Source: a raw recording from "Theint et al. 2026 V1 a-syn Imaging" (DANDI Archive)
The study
Lewy body dementias involve alpha-synuclein aggregates in cortical neurons and impaired visual perception. The authors injected primary visual cortex (V1) of Thy1-jRGECO1a mice with alpha-synuclein pre-formed fibrils, which seed aggregates, or a control solution, and imaged them awake through a cranial window over the following months.

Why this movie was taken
It is one of many recordings, of spontaneous activity or of responses to drifting gratings, made to compare neuronal activity between treatments and over time. Here the awake, head-fixed mouse faces a black screen 4 months after injection; no stimulus is given. The file does not say which injection it got. Two-photon imaging of upper-layer V1: jRGECO1a brightens in neurons and their processes when they fire; it does not report aggregates. Left: fluorescence, fixed contrast. Right: dF/F of the same field against each pixel's 30th percentile, black 0% to white +86%, smoothed, dim pixels damped; faint flickering grain is photon noise. Pixels 1.1 µm. Raw rate 10 Hz, 4 frames averaged: 150 frames, 0.4 s apart, 0 to 59.6 s, an excerpt (raw frames 2166-2765 of 3000). Rigidly aligned; motion in depth remains; bleaching not corrected. Orientation may be rotated or mirrored.

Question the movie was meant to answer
Which neurons are active without visual stimulation, how often, and how is their activity distributed in space and time?

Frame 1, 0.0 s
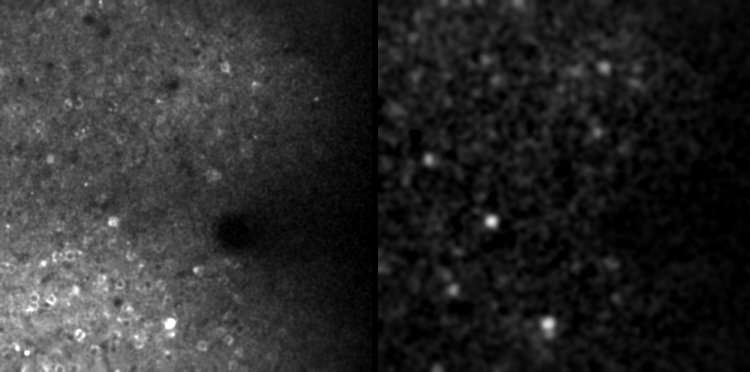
The system is a population of upper-layer neurons in V1 of an awake mouse, mostly excitatory pyramidal cells, as in other Thy1-jRGECO1a lines (PMC6181368). When such a neuron fires, calcium enters through voltage-gated channels and jRGECO1a brightens, then dims quickly: in V1 of anesthetized Thy1-jRGECO1a mice the signal halves in about 110-180 ms (PMC6181368), well under one 0.4 s frame. Each flash therefore reports very recent spiking, probably a burst, and a signal that holds over several frames suggests continued firing. Many somata appear as rings because the indicator is exported from the nucleus, while the haze between them is neuropil, the mixed dendrites and axons. Small, steady bright specks may be indicator held in lysosomes, a known trait of jRGECO1a (PMC4846379). The round dark gap is probably a blood vessel, and the dim flank is poorly sampled, so silence there means little.

With no stimulus, firing must come from recurrent cortical input, thalamic drive and arousal or movement. The recording asks who fires, how often and whether together; alpha-synuclein seeding could alter this, but the treatment is unknown here.

At this moment the network is sparsely active: two well-separated somata carry strong calcium signals, a handful of others are weakly raised, and most labelled cells sit near baseline. The neuropil is about 8% above its usual level, so a weak population-wide drive may accompany this scattered individual firing.

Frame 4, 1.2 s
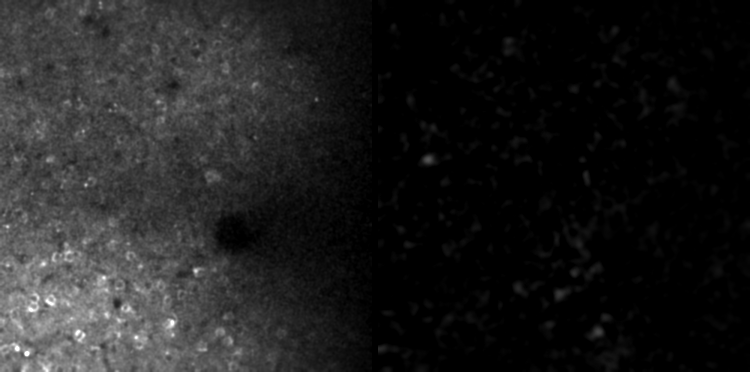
The neurons pass through a brief, staggered bout of firing and then fall quiet. The bright soma at the margin of the dense cluster loses more than half its signal within 0.4 s. As it does, a weakly raised cell farther out in the sparser region climbs to its peak, roughly doubling its fluorescence, a second soma lights beside the still-active cell in the densely labelled area, and another fires near the far edge. All are dimming by 0.8 s, and by 1.2 s only the peaking cell keeps a faint signal. Since the indicator can fall within a single frame, its slower fade suggests spiking that tapers off.

The neuropil also rises, to about 13% at 0.4 s, and then drops to baseline. Spikes in different cells within about half a second, plus a neuropil change, suggest a weak shared drive, perhaps a fluctuation in recurrent input or arousal. However, the gap's outline and some ring-shaped somata change by 1.2 s, so tissue movement in depth may exaggerate the field-wide fall.

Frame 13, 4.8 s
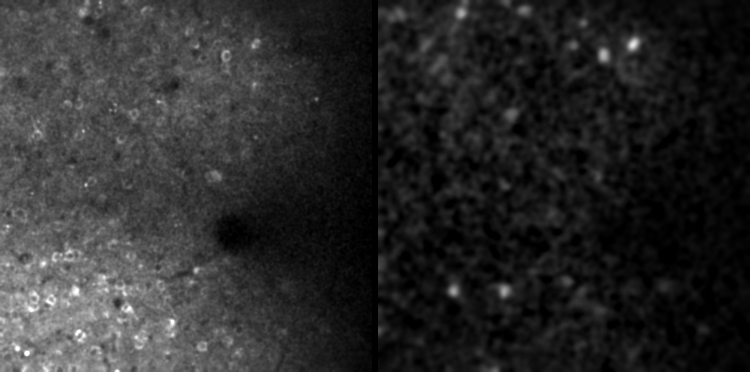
The network stays sparse, with a few neurons firing brief bursts at different times. After a near-silent moment at 2.4 s, one soma in the sparser region across from the dense cluster fires strongly from 2.8 s, reaching about +170% at 3.2 s, when another fires at the field's edge. The first has largely faded by 3.6 s, as a cell between the presumed vessel and the cluster peaks. By 4.0 s the first is near baseline and the second has halved, fitting short bursts followed by calcium clearance.

By 4.8 s the first neuron is active again, now with a close neighbour and two cells in the dense cluster. It was at baseline 0.4 s earlier, so this is a second burst, which suggests that some neurons are especially excitable or strongly driven, while their partners change. Shared input could explain the pairing, but one coincidence cannot establish it.

Neuropil signal is higher at 1.6, 3.2 and 4.8 s and lower between, perhaps reflecting fluctuating population drive. However, ring-shaped somata and fine dark lines also change, notably at 4.8 s, so depth movement may contribute and the weaker field-wide swings are uncertain.

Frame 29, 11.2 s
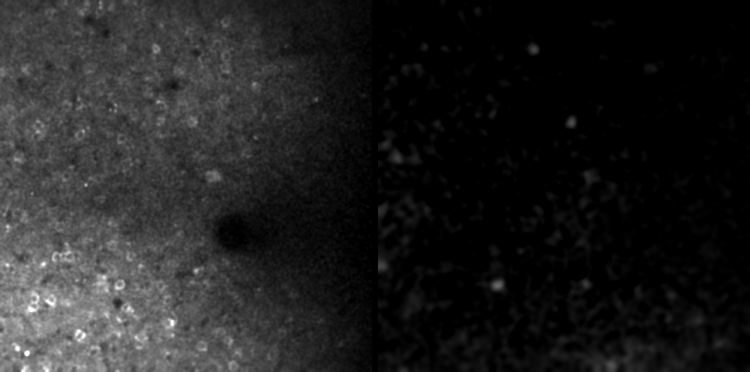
The network keeps handing activity from one small set of neurons to another while its neuropil rises twice, then nearly falls silent. By 6.0 s the pair active at 4.8 s has quieted, while a different sparse-region neuron and the cell that had peaked at 0.4 s show strong calcium signals; both have faded by 6.8 s. At 8.0 s a separate set fires, including the neuron between vessel and cluster and one at the field's edge.

Two neighbouring sparse-region neurons take turns. The first is bright at 8.0 s and fades, its neighbour peaks at 8.8 s while the first is silent, and the first fires again at 10.0 s. Both rings stay in view throughout, so a depth shift does not explain the exchange; the neurons probably receive partly separate input.

Neuropil stays about 10% up from 4.8 to 6.4 s, then climbs steadily from 8.0 s to +13% at 9.6-10.0 s with little strong somatic firing. Rises lasting over a second fit diffuse recurrent or arousal-related input better than single-frame swings do.

By 11.2 s only a few somata are weakly active and neuropil has dropped. Reduced shared drive could explain this, but somatic outlines also change, so depth movement probably contributes.

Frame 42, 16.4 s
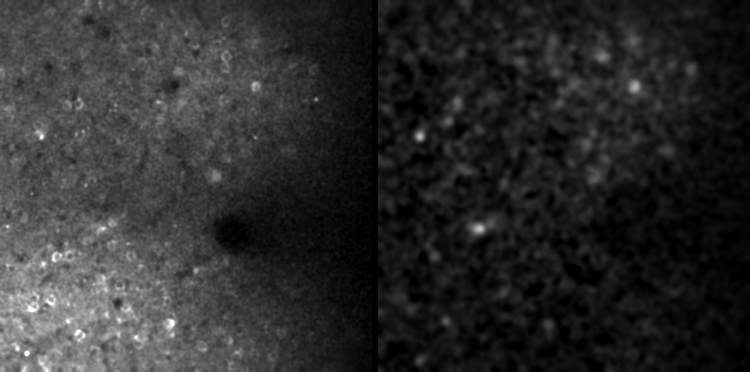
The network moves from sparse firing into a more widespread rise, with the neurons taking part still changing. At 12.0 s three well-separated somata carry calcium signals against a quiet neuropil, one of them beside the presumed vessel. By 12.8 s these have faded, while several cells and the neuropil rise together far from the vessel in the sparse region; the neuropil falls by 13.6 s.

Two neighbours and a more distant soma fire at 14.8 s. At 15.6 s an adjacent pair near the dense cluster replaces them, and the vessel-side cell is weakly active again. By 16.4 s a neuron bordering the cluster and two in the sparse region are strongly active, with neuropil raised most in the sparse region, perhaps from shared recurrent or arousal-related input.

One sparse-region soma signals at 12.0 and 13.6 s but not at 12.8 s. Because its ring also vanishes, depth movement could mimic repeated bursts and patchy neuropil rises.

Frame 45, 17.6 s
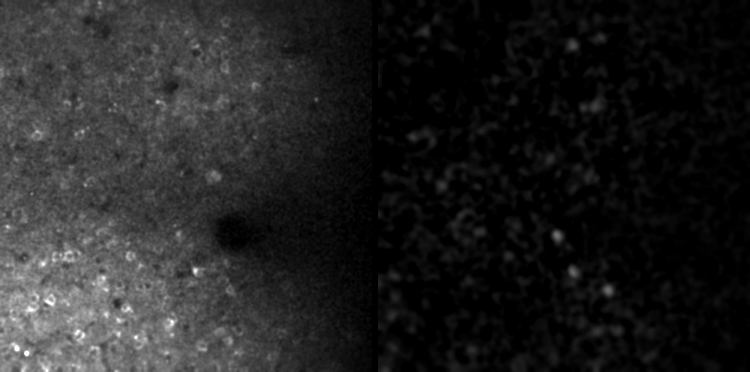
The network passes its activity from the sparse region to a small group beside the presumed vessel, then quietens. The neuron near the field's edge on the sparse side peaks at 16.8 s, is little dimmer at 17.2 s and close to baseline at 17.6 s, so it probably spiked for about half a second before its calcium cleared. At 17.2 s two somata flanking the vessel rise together by nearly 80%, and one in the sparse region lights up, while neuropil remains raised. By 17.6 s all three have dimmed, while a third vessel-side cell, lying between the other two, appears. The simultaneous onset of the flanking pair could reflect shared input, but one episode cannot show it.

The signal bordering the dense cluster falls from about +60% at 16.4 s to +14% within 0.4 s, a drop that this fast indicator allows after a brief burst, and is weakly back at 17.2 s.

Neuropil is lowest at 17.6 s, probably from weaker population drive, although somatic outlines and fine dark lines shift again, implicating depth movement.

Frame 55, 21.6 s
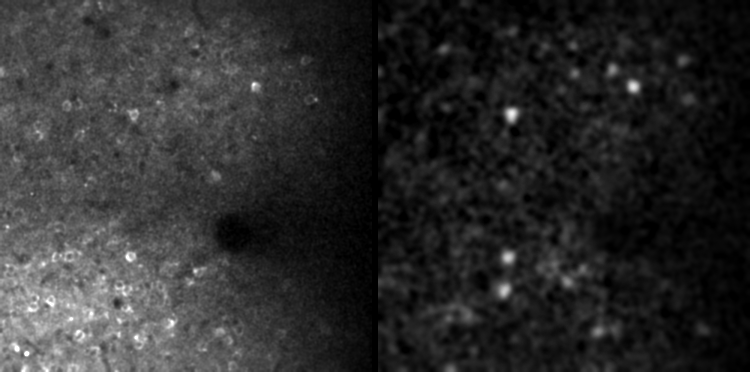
The network stays sparse for about three seconds, then enters a broader rise in which strong firing appears on both sides of the field. The vessel-side group is mostly quiet by 18.4 s, when two neighbours at the sparse region's outer edge fire weakly; they too have largely faded by 18.8 s. One soma with a dimmer neighbour fires at 19.6 s, and a different sparse-region neuron peaks at 20.4 s and is nearly gone 0.4 s later, fitting brief bursts in changing cells.

By 21.6 s two distant sparse-region neurons and two in the dense cluster carry strong calcium signals, with several weaker somata and raised neuropil across much of the field. Their coincidence suggests shared recurrent or arousal-related drive, although most labelled cells do not join in strongly. New ring-shaped somata and a shifted dark line show that depth changed too, so the neuropil rise and weaker somatic signals are less certain than the four strong ones.

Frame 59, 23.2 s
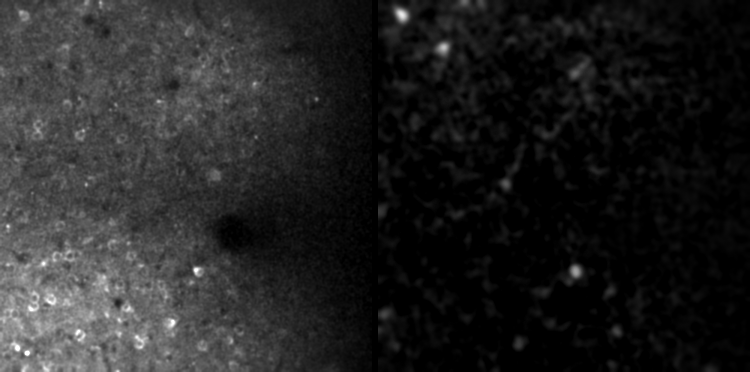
The broad rise collapses into a local signal: two touching neurons between the vessel and the dense cluster, one of them already building at 21.6 s, are bright together at 22.0 and 22.4 s. Shared input or direct coupling could explain this, but they soon diverge. By 22.8 s the neuron that had been building falls to less than a third of its peak, as a brief burst would, while its partner dims only slightly and stays raised through 23.2 s. Many other outlines switched at 22.0 s and stay changed, so the partner's persistence may owe as much to a depth position that brings it into focus as to continued spiking. A neuron at the field's edge also peaks at 22.0 s and fades by 22.8 s, as expected of calcium clearance.

By 23.2 s activity has also appeared in two neurons in the far corner of the sparse region. A faint thread ending in a small spot could be an active dendrite, though it is barely above the noise.

The four strong signals of 21.6 s fall to between one fifth and two fifths of their height within 0.4 s, which clearance with this fast indicator can produce by itself. The neuropil falls with them, perhaps through withdrawn population drive, although the depth change may add to its drop.

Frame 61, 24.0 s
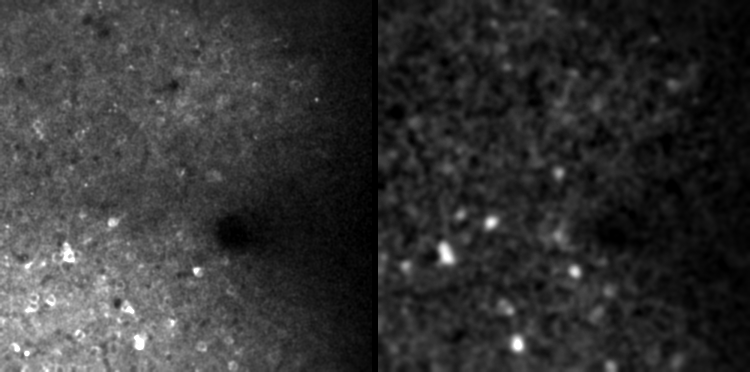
The network shifts its firing from the sparse corner to the dense cluster and its margin, where several neurons become active as the neuropil rises. The two corner neurons have quietened by 23.6 s, when one soma each in the sparse region and at the field's edge signals briefly, along with two at the cluster's margin. By 24.0 s one of those margin signals has strengthened into an elongated shape, either touching somata or a soma with its proximal dendrite, and another margin neuron and one inside the cluster fire strongly. Neuropil reaches about 15% above baseline. Shared recurrent or arousal-related drive could recruit them together.

The neuron between vessel and cluster stays bright from 23.2 to 24.0 s. It may keep spiking, but the tissue has also held a similar depth position since 22.0 s, which could keep this cell in view.

Several rings vanish and dark lines appear at 24.0 s, so depth movement may inflate the field-wide rise. The margin signal that built over two frames is more secure. The possible dendrite did not persist, leaving that reading unsupported.

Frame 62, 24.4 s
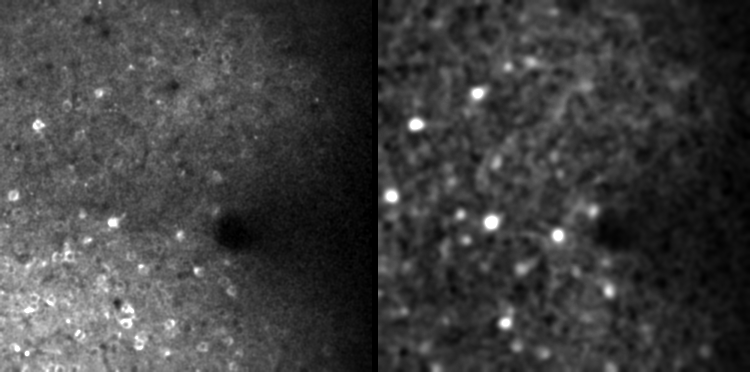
The network recruits neurons across much of the field, the broadest and strongest activation so far, with about 14 somata more than 50% above baseline and neuropil up by about 25%. Three well-separated sparse-region neurons go from near baseline to more than double their fluorescence within 0.4 s. A margin neuron and a vessel-side cell, both already raised at 24.0 s, climb further, while a cluster neuron and a second vessel-side cell join in. Shared recurrent or arousal-related drive is plausible, though most labelled cells still do not fire strongly.

The neuron between vessel and cluster loses about half its signal but remains raised. The elongated margin signal fades, leaving ring-shaped outlines there, as clearance after a brief burst would.

The imaged plane shifts at the same moment: outlines across the field, including the vessel's edge, change abruptly. Depth movement may therefore bring in some of the new cells and the faint curved neuropil bands. Axial motion often accompanies movement in awake mice (PMC7318612), so a movement might both displace the brain and raise cortical drive, though none is recorded here. Recruitment is best supported for the two neurons that built up over two frames.

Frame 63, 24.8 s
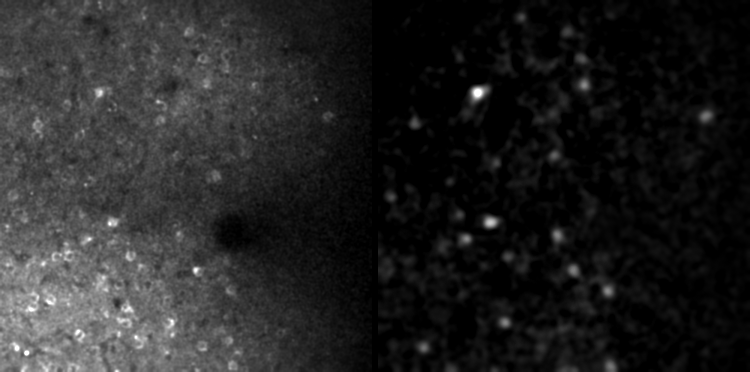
The broad recruitment ends within 0.4 s, leaving strong calcium signals in only three neurons: one in the sparse region, as bright as before; the margin neuron, at a little over half its peak; and one on the dim flank, which more than doubles its fluorescence although the weak light there damps its display. The first has probably kept spiking, while the second fits calcium clearance, perhaps with some further spikes. The other two sparse-region neurons and the vessel-side cell fall to about a quarter to two fifths of their 24.4 s level, which matches clearance with this fast indicator and supports real firing in the same somata.

Neuropil drops from about +25% to baseline across the whole field, as it would if shared recurrent or arousal-related drive were withdrawn. However, new ring-shaped somata appear while others fade, so depth movement may steepen the neuropil fall. It also leaves open whether the flank neuron fired or came into focus, since its ring came into view at the same time. The curved neuropil bands do not persist, so they give no evidence of active processes.

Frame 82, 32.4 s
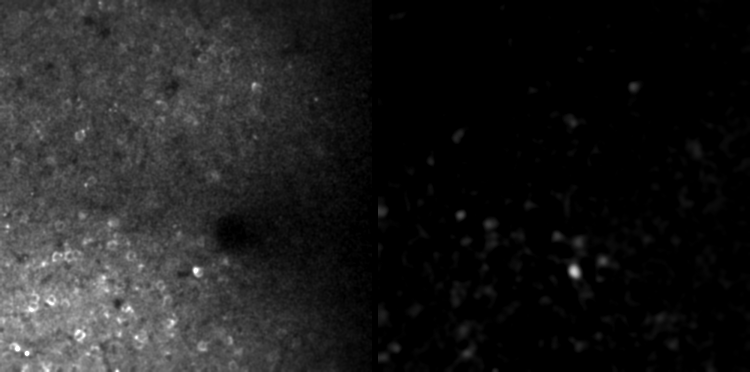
The network settles back to sparse firing, with strong bursts in one or a few neurons at a time. A neuron on the dim flank stays strongly raised until about 26.0 s and fades by 28.0 s, a course smooth enough to favour firing. One ring-shaped soma at the dense cluster's margin fires intensely from 25.6 to 26.8 s, its whole profile filling with signal, and is weak again by 27.2 s with its ring still visible, so it probably spiked for over a second. A sparse-region soma stays moderately active at 26.0 and 27.2 s and is quiet by 28.8 s.

A cluster neuron fires at 27.6 s, and another sparse-region neuron bursts at 30.8 and 31.2 s. At 32.0 s a third sparse-region neuron doubles its fluorescence for one frame, with weaker signals in three or four other somata. By 32.4 s the soma between vessel and cluster is the main active cell, probably one of the touching pair seen at 22.0 s. It appears as other outlines change, so a return to the depth that shows it is as likely as recurrent firing.

The changed plane of 24.4 s persists through this interval, so some newly prominent cells may simply be in better focus. Neuropil falls by about 12% at 32.4 s, when outlines shift again.

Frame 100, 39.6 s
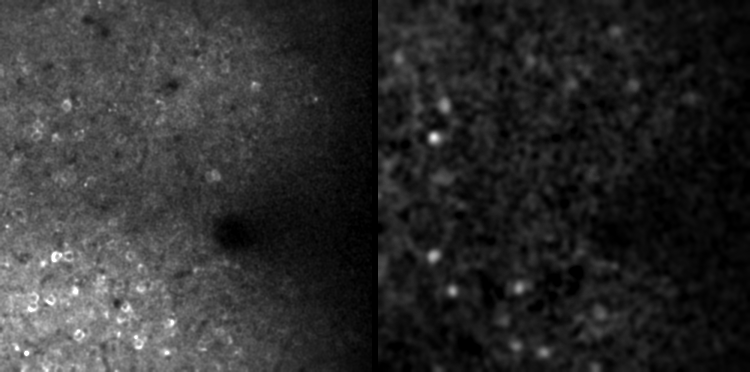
The network swings between broader recruitment and near-silence. At 33.6 s, as the neuron between vessel and cluster quietens, several sparse-region and cluster neurons fire along with a neuropil rise. By 34.8 s that set is quiet and only two neurons, within and beyond the cluster, stand out. The tissue returns toward its earlier depth at about 34 s, so part of this turnover may be apparent.

Neuropil rises again at 36.0 s with little strong somatic firing, and at 38.4 s with one intense soma at the field's edge; between them, a different edge neuron doubles its fluorescence at 36.8 s against dark neuropil, and by 37.2 s almost everything is near baseline. Neuropil may therefore carry input or activity from cells outside this plane rather than simply echoing the visible somata.

By 39.6 s two nearby sparse-region neurons and several cluster neurons are active, perhaps recruited by shared recurrent or arousal-related drive. One of that pair was also moderately raised at 36.0 s. A cluster neuron gives the best evidence of firing: its ring was visible before and has brightened. Depth movement still weakens the rest, since the soma between vessel and cluster has gone, leaving a thin line and dF/F dropouts.

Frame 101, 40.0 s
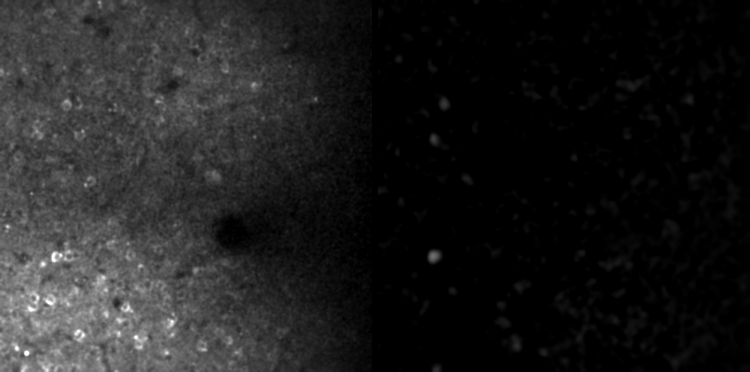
The network drops back from broad recruitment to near-silence within 0.4 s, with only a few neurons still carrying calcium. The cluster neuron whose ring had brightened is now the strongest, only slightly dimmed and with its ring still in view. The indicator would have lost most of its signal in that time, so this neuron probably kept spiking, which supports the earlier reading of real firing.

The sparse-region pair also leaves residues in the same two somata, so both probably did fire. The brighter member falls to about a third of its level, as clearance after a burst would, while its neighbour loses less and may have fired a few more spikes. Most of the other cluster cells are back near baseline.

Neuropil falls across the whole field by about 16%, as withdrawn recurrent or arousal-related drive could produce. However, a ring-shaped soma has newly come into view in the sparse region, its slight dF/F rise therefore doubtful, so depth movement may exaggerate the fall.

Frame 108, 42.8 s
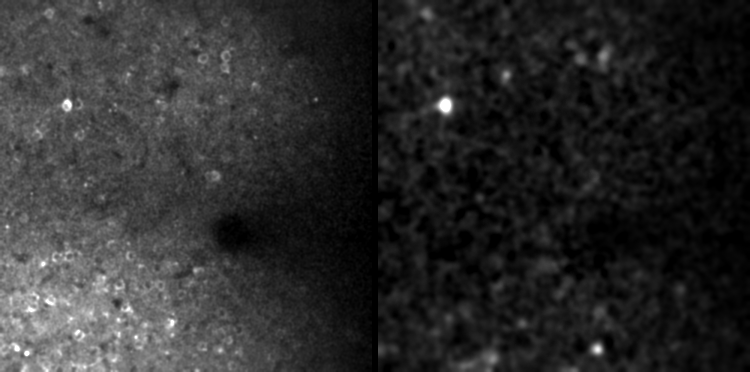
The network climbs out of near-silence through a sustained low-level rise, and one neuron then fires intensely. The cluster neuron is near baseline by 40.4 s, once its spiking stops, and the sparse-region pair is faint. From 40.8 s neuropil is raised, first mainly in the sparse region, and stays modestly up, by 3-9%, in the later frames. Lasting about 2 s, like the larger rises at 4.8-6.4 and 8.8-10.0 s, it fits a real increase in recurrent or arousal-related drive better than single-frame swings do.

Different cells join in turn: a sparse-region soma and the one between vessel and cluster at 41.6 s, both dimmer by 42.0 s, then corner neurons and several in and around the cluster by 42.4 s.

At 42.8 s one of the earlier sparse-region pair more than doubles its fluorescence, the strongest signal in the field, while a cluster neuron also fires. The sparse-region soma was already visible and now fills with signal, so a strong burst is more likely than a depth shift. Its neighbour stays quiet, so the pair does not always fire together. Other weak signals near newly visible rings remain doubtful.

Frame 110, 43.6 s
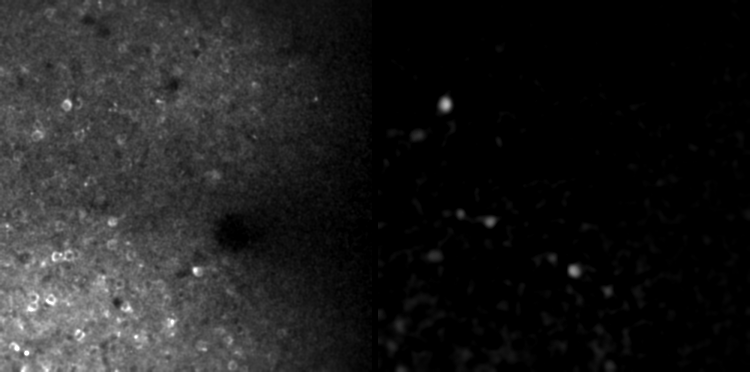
The intense sparse-region burst winds down as a neuron between vessel and dense cluster takes over, while the wider network falls quiet. The bursting cell holds its signal at 43.2 s, so it probably kept spiking, then dims by 43.6 s with its ring visible again. This graded decline confirms a real burst followed by calcium clearance, and its neighbour again stays quiet.

The neuron between vessel and cluster, faintly outlined at 42.8 s, brightens over two frames, which favours real firing. A soma at the cluster's sparse-region margin also rises, with a thin thread toward a small spot at 43.6 s. This could be a proximal dendrite, but the soma came into view only at 43.2 s, so depth movement may contribute.

Neuropil weakens at 43.2 s, then collapses, perhaps as recurrent or arousal-related drive ends after nearly 3 s. Several sparse-region rings vanish too, so a depth shift probably steepens that fall.

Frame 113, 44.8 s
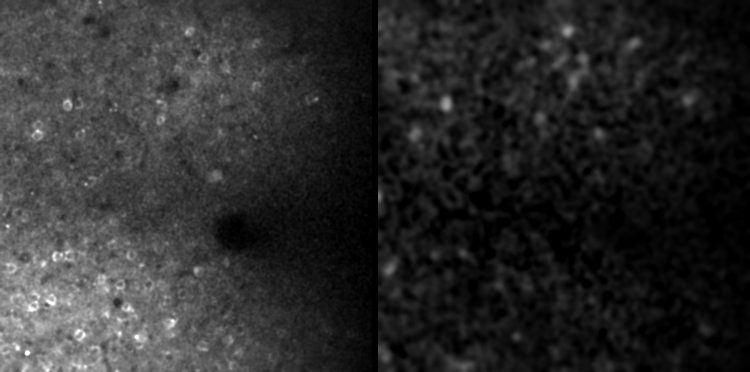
The network shifts from a few strong bursts to a diffuse, low-level rise, with neuropil climbing from 44.0 s and highest across the sparse region by 44.8 s. A build-up over three frames fits renewed recurrent or arousal-related drive, though few somata fire strongly.

The sparse-region neuron stays bright at 44.0 s, falls to about a quarter of that at 44.4 s and is active again at 44.8 s. The fall matches the indicator's own decay, so this is probably a second burst, although its ring also weakens at 44.4 s and a depth shift may have hidden continued firing. A different soma nearby, probably the edge-side neuron that fired at 16.8 and 20.0 s, builds to a plateau at 44.0-44.4 s and then dims slowly, so the two overlap without firing in lockstep. The bursting cell's partner from 39.6 s stays quiet.

The neuron between vessel and cluster loses most of its signal by 44.0 s, as clearance allows. The margin soma fades more gradually, but its thread is gone, leaving the dendrite reading unsupported. Several weak signals in the far sparse region coincide with newly visible rings and remain doubtful.

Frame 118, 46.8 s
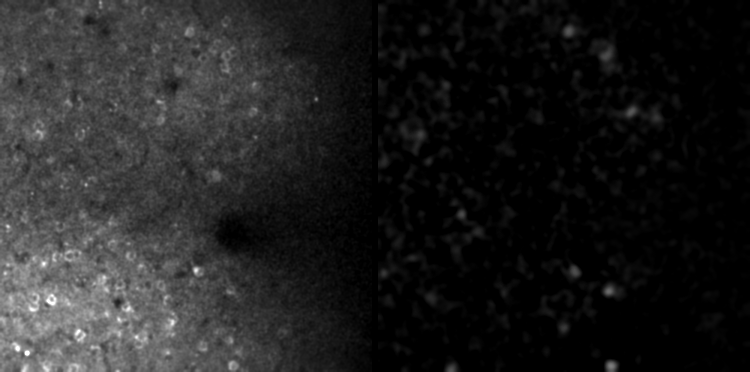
Two sparse-region neurons fire intense, overlapping bursts, then activity weakens there and modest signals appear near the vessel. The first, probably the neuron that reactivated at 44.8 s, climbs through 45.2 s to a peak at 45.6 s of about +160% and stays strong at 46.0 s. This multi-frame climb in a visible soma shows a real second burst. The other, only weakly raised at 45.2 s, is bright by 45.6 s and fades gradually from 46.0 to 46.8 s, probably as its spiking tapers and calcium clears. Shared input could explain the overlap, but their onsets and declines differ.

The first neuron keeps rising at 45.2 s while neuropil falls, so its firing does not simply follow field-wide drive. By 46.8 s neuropil is lowest, and modest signals appear in a soma between vessel and cluster, another nearby, which was also raised at 45.6 s, and one at the field's edge. Outlines shift at 46.8 s, and the first neuron's ring has almost vanished, so depth movement probably contributes to this change, most clearly for the soma between vessel and cluster.

